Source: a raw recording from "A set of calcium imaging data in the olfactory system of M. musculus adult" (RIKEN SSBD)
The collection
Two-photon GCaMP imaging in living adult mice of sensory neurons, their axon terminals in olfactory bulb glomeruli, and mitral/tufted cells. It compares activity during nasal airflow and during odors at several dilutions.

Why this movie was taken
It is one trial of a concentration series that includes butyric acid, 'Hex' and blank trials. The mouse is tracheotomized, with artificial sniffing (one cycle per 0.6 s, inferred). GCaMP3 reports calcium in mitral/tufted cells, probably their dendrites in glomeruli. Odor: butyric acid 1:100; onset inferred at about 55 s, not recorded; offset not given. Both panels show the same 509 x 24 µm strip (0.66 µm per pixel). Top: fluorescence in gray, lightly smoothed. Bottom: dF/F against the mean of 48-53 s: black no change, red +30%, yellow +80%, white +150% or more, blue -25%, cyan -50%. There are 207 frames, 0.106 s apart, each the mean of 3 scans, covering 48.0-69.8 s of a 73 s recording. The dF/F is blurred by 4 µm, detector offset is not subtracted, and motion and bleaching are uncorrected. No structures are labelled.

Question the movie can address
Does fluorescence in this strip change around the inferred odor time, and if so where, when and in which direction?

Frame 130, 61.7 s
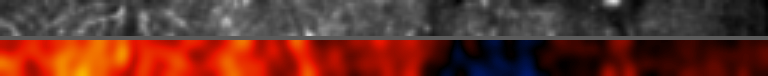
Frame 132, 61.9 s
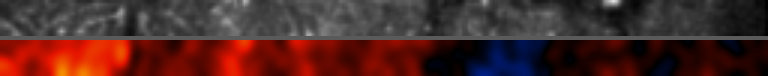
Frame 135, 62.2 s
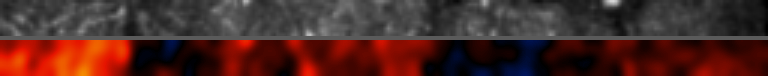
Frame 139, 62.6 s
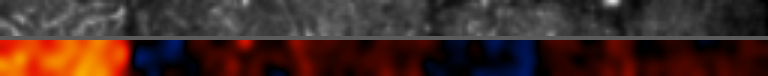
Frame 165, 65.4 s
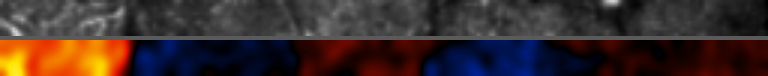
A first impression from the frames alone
One glomerulus stays driven for more than 8 s after the shared fall, after a dip and a second rise. Seen in frames: all three responders fall together by 61.7 s. The end glomerulus then stops near 29% at 62.0 s, climbs again to about 67% at 63.3 s, and keeps pulsing with each 0.6 s sniff, fading to about 40% by 69.8 s. Its neighbours return to rest. Established knowledge: slow GCaMP3 unbinding can prolong a decay but cannot produce a new rise. Inference: a second, slower drive takes over in this glomerulus. It could be lingering odorant at a sensitive receptor, receptor firing that outlasts the odor, or self-sustained dendritic or external tufted cell excitation. The dip suggests two processes in sequence, such as a brief inhibition after odor removal followed by after-discharge, rather than one slow decay.

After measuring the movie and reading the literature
A glomerulus reactivates after odor ends, sniff-timing shifted
In both of two butyric acid trials from one mouse, one cluster of nerve-cell branches in the olfactory bulb dimmed for under a second when the odor apparently ended, then lit up again for about 8 seconds, pulsing nearly half a sniff out of step with its pulses during the odor.

Tests that would decide the cause could not be run: there is no odor or valve trace, no receptor-terminal movie of this glomerulus, no airflow stop, and all four companion movies are used. What follows is a firm observation with an open mechanism, from 2 of 2 butyric acid trials in one mouse.

In the 1:100 trial the driven regions fall together from about 61.3 s. The neighbor Mid decays to 3-6% of plateau. End stops at about 29% near 62.0 s, climbs to about 55% (running mean 0.79 to 1.48), and is still at 1.00 at the end, against a baseline scatter of 0.027. A slow indicator cannot rise again, so drive is renewed. Inhibition in the dip is not shown: End never falls further than its neighbor. The 1:8100 trial repeats fall, trough (61.9 s) and rise (63.5 s) in End. Blank and Hex trials (0 of 3) do not, but they drive End only weakly.

New in this check, End's sniff-locked pulses change timing at offset. Phase is steady for eight cycles, then moves within one to two sniffs by 157 deg at 1:100 and 190 deg at 1:8100, and stays there. Third moves by 23 deg or less. Raw gray, color panel and motion-registered data agree, as do all column blocks. Main has a 1.4 um motion excursion shortly before offset; registration with a working positive control leaves dip and tail intact. Three-scan averaging spans 64 deg and cannot produce the jump.

Residual butyric acid on sensitive receptors is the leading explanation (about 45%, inferred). G4 supports it: after Hex (2 of 2) it falls below baseline, after 'Bua 1:8100' (1 of 1) it continues, though peak drive was similar. Several measurements speak against it: the tail is nearly equal at 81-fold different dilution, G4 has no tail at 1:100, and dilution moved End's odor phase by only 13 deg. A bulb OFF or rebound response (25%) and receptor after-firing (20%) remain open.

Measurements also speak against reading the phase switch as a signature of a special after-odor state. G4's phase inverts by about 175 deg when Hex excites it (2 of 2), by 160 deg at odor onset in main without net excitation, and by 128 deg at offset in 1:8100. Phase may simply follow any change of drive. I have lowered the novel case to 0.18.

The nearest paper I opened, PMC8474650, reports on-plus-off responses in 28 of 500 output measurements. PMC13066794 reports long OFF responses, mostly in glomeruli not excited by the odor. What is left as new is the one-to-two-sniff phase switch accompanying the second rise, in one glomerulus and two trials; the source paper and an odor-afterimage paper could not be read.

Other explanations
1. Bulb OFF or rebound response, by release from inhibition or tufted-cell self-excitation (about 25%). For: dip then rise, new phase; G5, not excited by odor, brightens after offset with similar timing (62.8 s main, 62.6 s at 1:8100). Against: G4 after Hex undershoots (2 of 2 Hex trials).
2. Receptor neurons keep firing through slow unbinding or transduction (about 20%). For: odorant-specific, similar at both dilutions. Against: gives no dip and rise by itself.
3. A second odor pulse or partial valve closure (about 5%). A partial closure alone predicts a step, not dip and recovery; a second pulse cannot be excluded without a trace. G4 after Hex shows no such pulse.
4. Slow GCaMP3 decay (under 2%): cannot rise again.
5. Motion, focus, bleaching, display (under 3%): registered data, dendrite shapes and the repeat argue against it. A small focus change cannot be measured in one plane.

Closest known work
Nearest opened: PMC8474650 (passages): two-photon mitral/tufted glomeruli, 28 of 500 measurements with both on and off responses, most returning to baseline, such complex dynamics not seen in input. Same: ON plus post-offset response in one output glomerulus. Left as new: the sniff-phase switch under artificial sniffing and the similar tail at 81-fold different dilution.
PMC13066794 (passages): lasting mitral/tufted OFF responses, odor timing checked by PID. Differs: ON and OFF populations nearly exclusive and anticorrelated.
PMC8059884 (passages): glutamate drive to mitral/tufted dendrites, some slow to return after offset. Differs: no dip and second rise in passages read.
PMC11908152 (passages): high-affinity glomeruli rise then fall with concentration; relevant to G4.
PMC6397952 (passages): mitral/tufted responses to concentration decrements.
PMC3761593 (odor afterimage, Patterson 2013): could not be opened; title only, from a check's references, which also list Matsumoto 2009 on persistent mitral discharge (not opened).

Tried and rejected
- Motion: tested with a positive control; main has a 1.4 um excursion before offset, tail survives registration. My first drift printout was cut off and one script failed.
- Averaging: each frame pools 3 scans over 0.106 s, about 64 deg of a sniff; this blurs pulses but cannot turn them by 157-190 deg in one region while Third moves 8-23 deg. dF/F normalization does not alter phase; raw gray gives the same jump. A single 24 um strip cannot show the rest of the glomerulus.
- Different dendrites in odor and tail: early-odor and tail maps correlate 0.79 and 0.83, but late-odor and tail only 0.50 in main (0.89 at 1:8100); main's late window contains the motion excursion. Partial differences are not excluded in main.
- Sniff-clock change: 1.666 Hz in both Bua trials; Third moves -23 and -8 deg. In blank and Hex, End drifts -25 to -35 deg.
- Phase jump unique to End: rejected. G4 shifts +128 deg at 1:8100; G5 in main also appears to shift, but its odor amplitude (0.01) is too small to trust.
- Inhibition during the dip: not shown; End never falls below the neighbor's normalized decay.
- Tail equals End's resting rhythm: rejected; tail differs from baseline phase by 128-136 deg.
- Blank bump in End, 57-62 s (about 0.27): unexplained.

